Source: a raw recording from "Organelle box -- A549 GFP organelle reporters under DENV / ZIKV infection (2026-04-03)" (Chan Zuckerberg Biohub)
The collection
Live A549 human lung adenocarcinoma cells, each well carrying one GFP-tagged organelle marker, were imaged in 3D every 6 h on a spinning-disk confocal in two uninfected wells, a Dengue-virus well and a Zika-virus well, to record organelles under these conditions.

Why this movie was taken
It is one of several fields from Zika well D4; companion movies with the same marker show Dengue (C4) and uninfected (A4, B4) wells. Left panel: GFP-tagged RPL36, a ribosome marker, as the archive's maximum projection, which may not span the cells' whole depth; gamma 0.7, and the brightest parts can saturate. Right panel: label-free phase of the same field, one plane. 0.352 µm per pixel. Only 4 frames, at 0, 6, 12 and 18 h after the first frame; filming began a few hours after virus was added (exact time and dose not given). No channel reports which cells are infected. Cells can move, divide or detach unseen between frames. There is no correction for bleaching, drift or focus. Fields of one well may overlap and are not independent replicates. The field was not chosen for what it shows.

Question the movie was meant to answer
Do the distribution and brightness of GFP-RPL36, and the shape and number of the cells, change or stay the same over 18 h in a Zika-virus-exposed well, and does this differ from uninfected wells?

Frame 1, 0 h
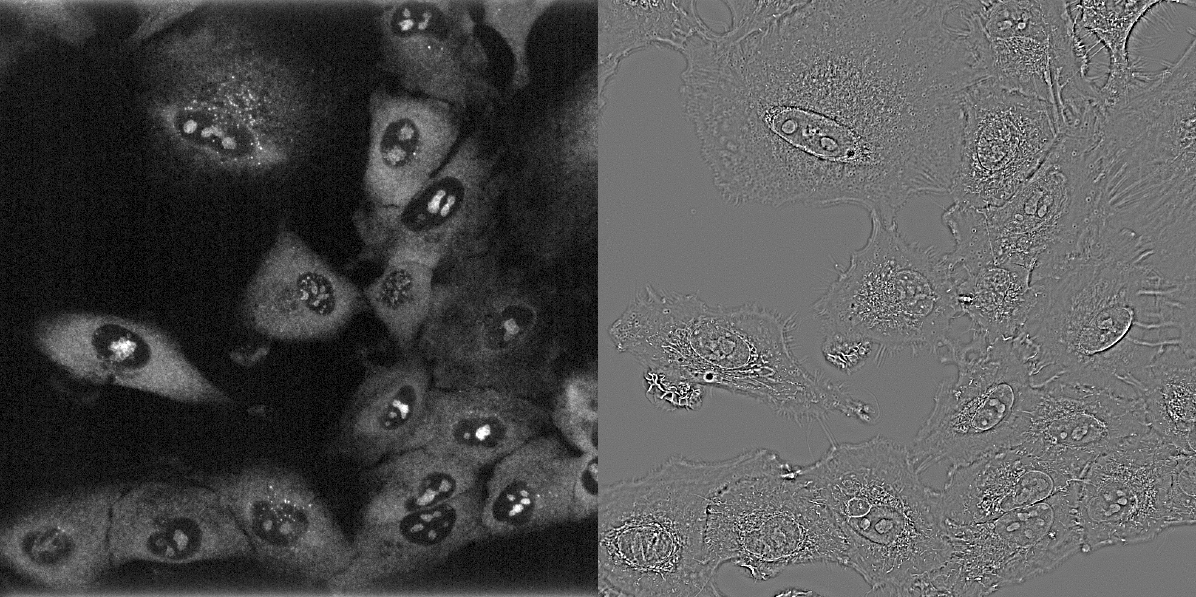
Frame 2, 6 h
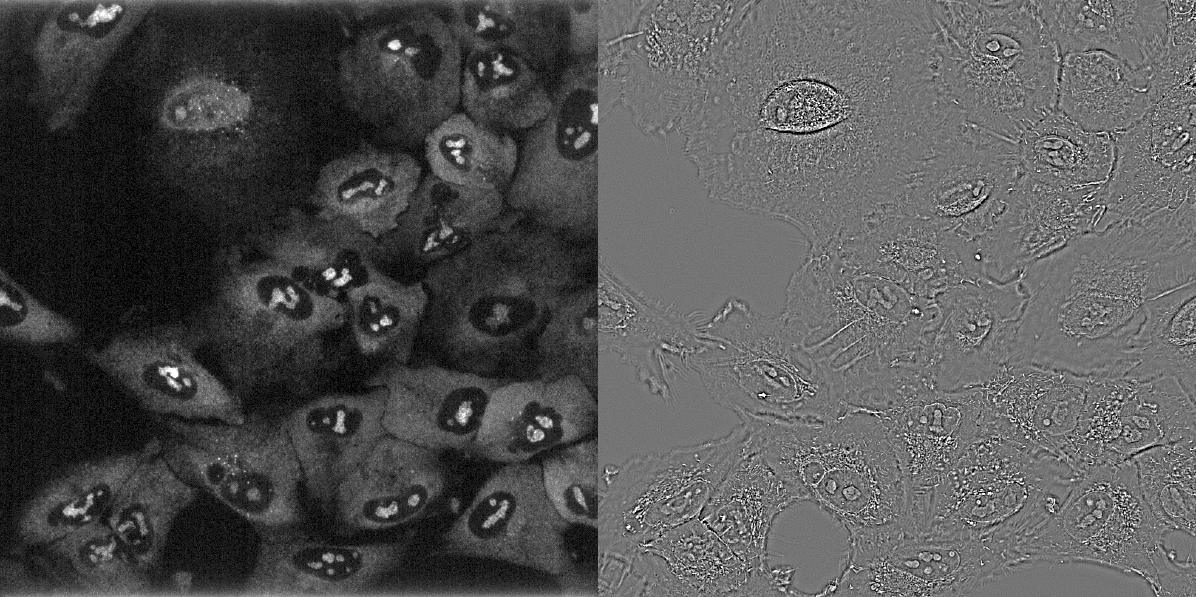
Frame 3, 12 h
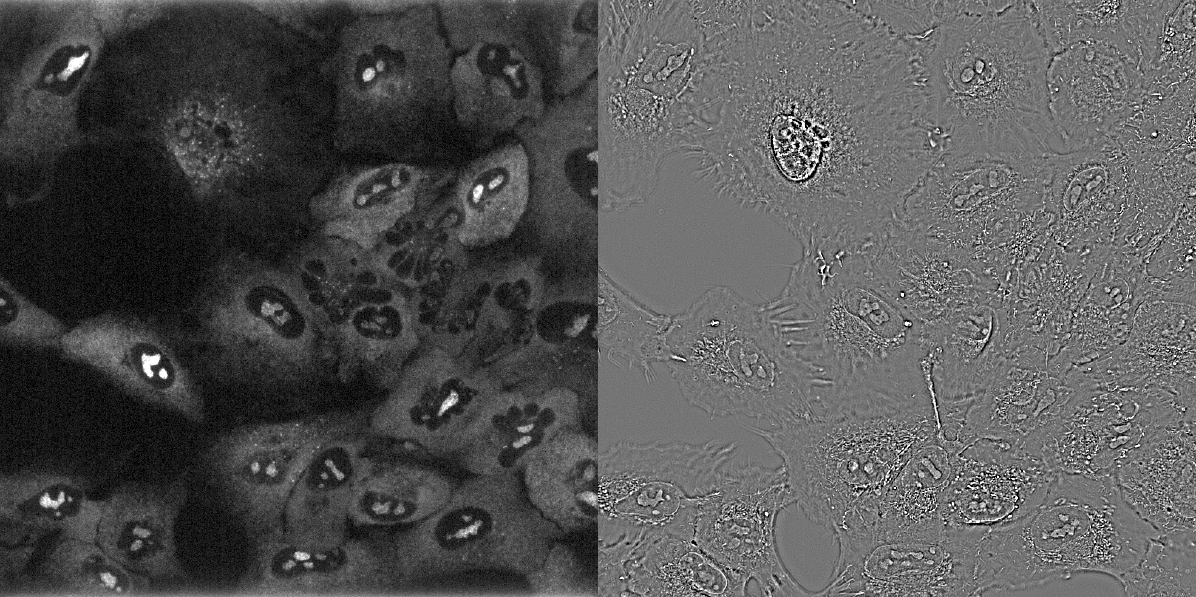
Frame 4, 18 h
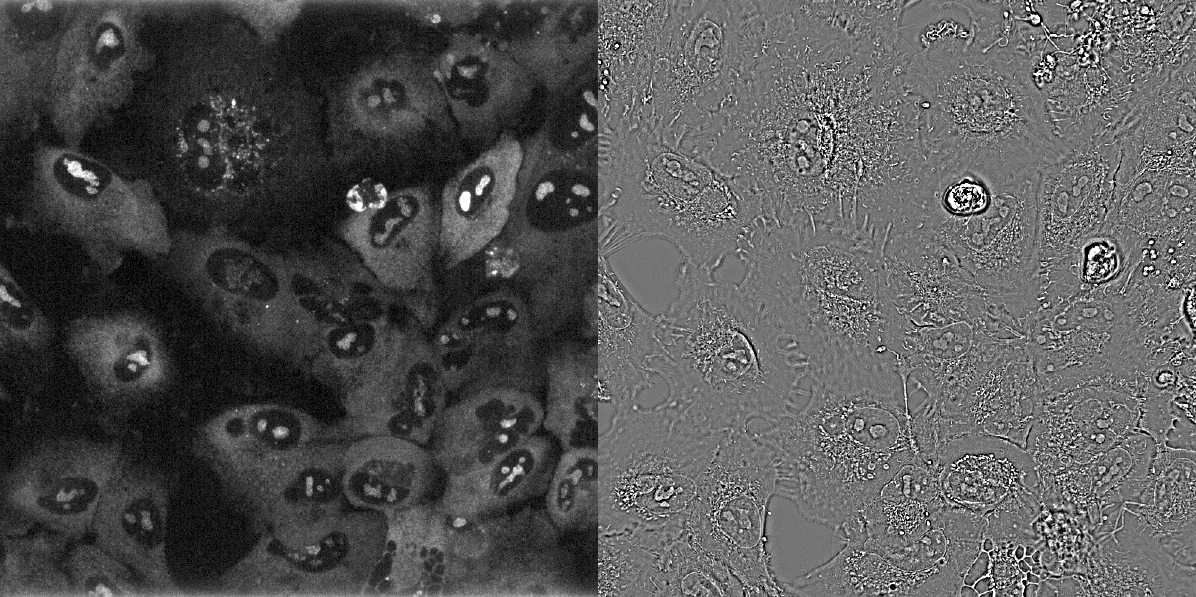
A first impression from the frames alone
Petal-like nuclear fragmentation that may arise in interphase instead of from failed mitosis. Seen: at 0 h the two central cells have single oval nuclei with many small nucleolar bodies. At 6 h one multi-lobed nucleus sits among oval ones here. At 12 h several adjacent cells hold rosettes of marker-free compartments around shared centres. At 18 h the rosettes are fewer. Established: scattered small nucleoli are typical of early G1, and cultured carcinoma cells usually need many hours before dividing again. Inference: if the fragmented nuclei belong to those recent daughters, a second, faulty mitosis within 6-12 h is unlikely. Interphase deformation, for example microtubule or dynein pull toward the organising centre with a weak lamina or a viral ER compartment, becomes more plausible. Identity across 6 h gaps is uncertain. The notes say single multi-lobed nuclei occur in uninfected fields, so the neighbour clustering is the unusual part.

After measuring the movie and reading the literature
Flower-shaped broken nuclei in a Zika-exposed well
In two of three films from one Zika-exposed well, at least five lung cells had nuclei split into rings of small lobes, but the six-hour gaps do not show which earlier cells they came from, or whether a faulty division broke them.

What cannot be tested comes first. With no DNA stain, no infection marker, no z-stack and six-hour gaps, the origin of these nuclei is open: neither a division producing a rosette nor a rosette forming without one was caught, 0 of at least 5.

The structures are there. At 12 h at least three touching cells hold rings of small compartments that exclude GFP-RPL36. Many are as dark as nearby nucleoplasm and some contain faint bodies, so they are probably nuclear lobes or micronuclei. A maximum projection cannot create dark compartments, but strands of overlying cytoplasm could exaggerate division of a nucleus. One of the three persists at 18 h.

The first reader argued that the rosettes belong to two recently divided cells and so arose in interphase. The images do not settle this. At 6 h three nuclei occupy the area, so at least one did not come from the pair without another division. Matching the pair to the two near-oval nuclei costs 72 px; matching the left cell to the many-lobed nucleus instead costs 77 px. Brightness is mixed: steady on the right (493, 469, 508), not on the left (538, 202, 495), and the spot beside the lobed nucleus (525) is as bright as the pair. Two similar pairs in the same well gave 0 rosettes among 4 nuclei six hours later, again linked only by position.

I lean to faulty mitosis between frames, at about even odds. In 2 of 2 positional links a lobed nucleus with bright nucleoli was followed by a rosette with faint ones (206 to 77; ZIKV_5 by eye). Against this, an intact neighbour is also dim (87), the persisting rosette stays dim for six hours (77, 75), and lobing precedes rosettes, as interphase pulling predicts.

Strict rosettes occur in two of three fields of the Zika well and in none of one Dengue and two uninfected fields. Milder lobing occurs in uninfected fields and at 0 h in the Zika well. Both automated counts failed on visible cases, and one well cannot separate virus from well.

The record has no paper. The nearest opened paper reports multipolar spindles and micronuclei in Zika-infected neural progenitors; a second reports multipolar spindles in HeLa cells. Under paclitaxel, multi-micronuclei always followed division. In A549 cells Zika gathers replication vesicles at the organising centre, so interphase pulling stays testable. What remains new is small: rosette-like nuclei in at least five A549 cells of one well, cause unknown.

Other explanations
Percentages for 1, 3 and 4 are alternatives to the leading explanation; 2 overlaps them.

1. Interphase pulling or fragmentation toward the organising centre (first reader), about 30%. For: lobes surround a centre, with GFP puncta in some; lobing at 6 h precedes rosettes; one 0 h daughter may be the lobed nucleus (near-tie match); ZIKV gathers replication vesicles at the organising centre by dynein in A549 cells. Against: the timing argument needs an unproven identity; at most two of three 6 h nuclei can come from the pair without another division; nucleolar signal falls too. In paclitaxel-treated cells, misshapen nuclei arose in interphase but multi-micronuclei always followed division.

2. Ordinary A549 nuclear instability, density or well effect, no virus role, about 35%. For: lobed nuclei with normal nucleoli occur in uninfected fields and at 0 h in ZIKV_5; one well only; ZIKV_3 of that well has no clear rosette. Against: no strict rosette in two uninfected fields.

3. Not nuclear lobes (vacuoles, or strands of overlying cytoplasm in the projection), about 10%. For: no DNA stain or z-stack; phase does not show lobe borders; vacuolated cells occur in the Dengue field. Against: petals match nucleoplasm in darkness, some contain faint bodies; the Dengue vacuolated cells keep a nucleus.

4. Early apoptotic fragmentation or cell fusion, about 7%. For: round bright bodies nearby at 18 h. Against: rosette cells are flat at 12 h; one rosette lasts 6 h.

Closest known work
Nearest: PMC5180086 (opened at passages): ZIKV in human neural progenitors; live H2B imaging shows multipolar spindles, laggards, micronuclei and death of progeny. Same: Zika with abnormal nuclei, divisions actually followed. Left as new here: rosette-like nuclei in A549 cells, at least 5 cells in one well, origin untested; rosettes are not in the passages read.

PMC5303270 (opened at passages): ZIKV causes supernumerary centriolar foci and multipolar spindles in HeLa and CHME-5 cells; the abstract says DENV-2 gives similar phenotypes in HeLa. Differs: fixed cells, not A549, no rosettes in the passages read.

PMC12863304 (opened at passages): paclitaxel deforms nuclei in interphase, whereas multi-micronuclei always followed division. Same: the two candidate origins compared. Differs: drug, no virus.

PMC13288479 (opened at passages): ZIKV and WNV replication vesicles gather at the organising centre by dynein in A549 cells. Gives a mechanism for the rival; no nuclear fragmentation in the passages read.

PMC8765745, PMC11786023 (not opened, search text only): taxane microtubules said to pull nuclei apart without mitosis.

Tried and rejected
1. Blob filter for small dark compartments: hit ordinary nuclei and borders, controls included; unusable.
2. Threshold and shape segmentation of petals: missed the visible rosettes in main frame 3 (2 clustered objects, both around the granular cell), so its zeros elsewhere carry no weight.
3. Shuffled tiles from 12 and 18 h of six movies (108 tiles; key): six scored as strict rosettes (20, 41, 82, 87, 88, 89), all from well D4 (main and ZIKV_5); 0 of 54 tiles from other wells. I had already seen the frames and tiles share cells, so this is not a blind test and no p-value is given.
4. Phase registration gave no usable shift.
5. Phase could not confirm lobe borders.
6. Lineage by distance and cytoplasmic brightness: near-tie (72 versus 77 px) and mixed brightness (left path 538, 202, 495; beside the lobed nucleus 525). My first draft used these to reject the first reader's identity; withdrawn.

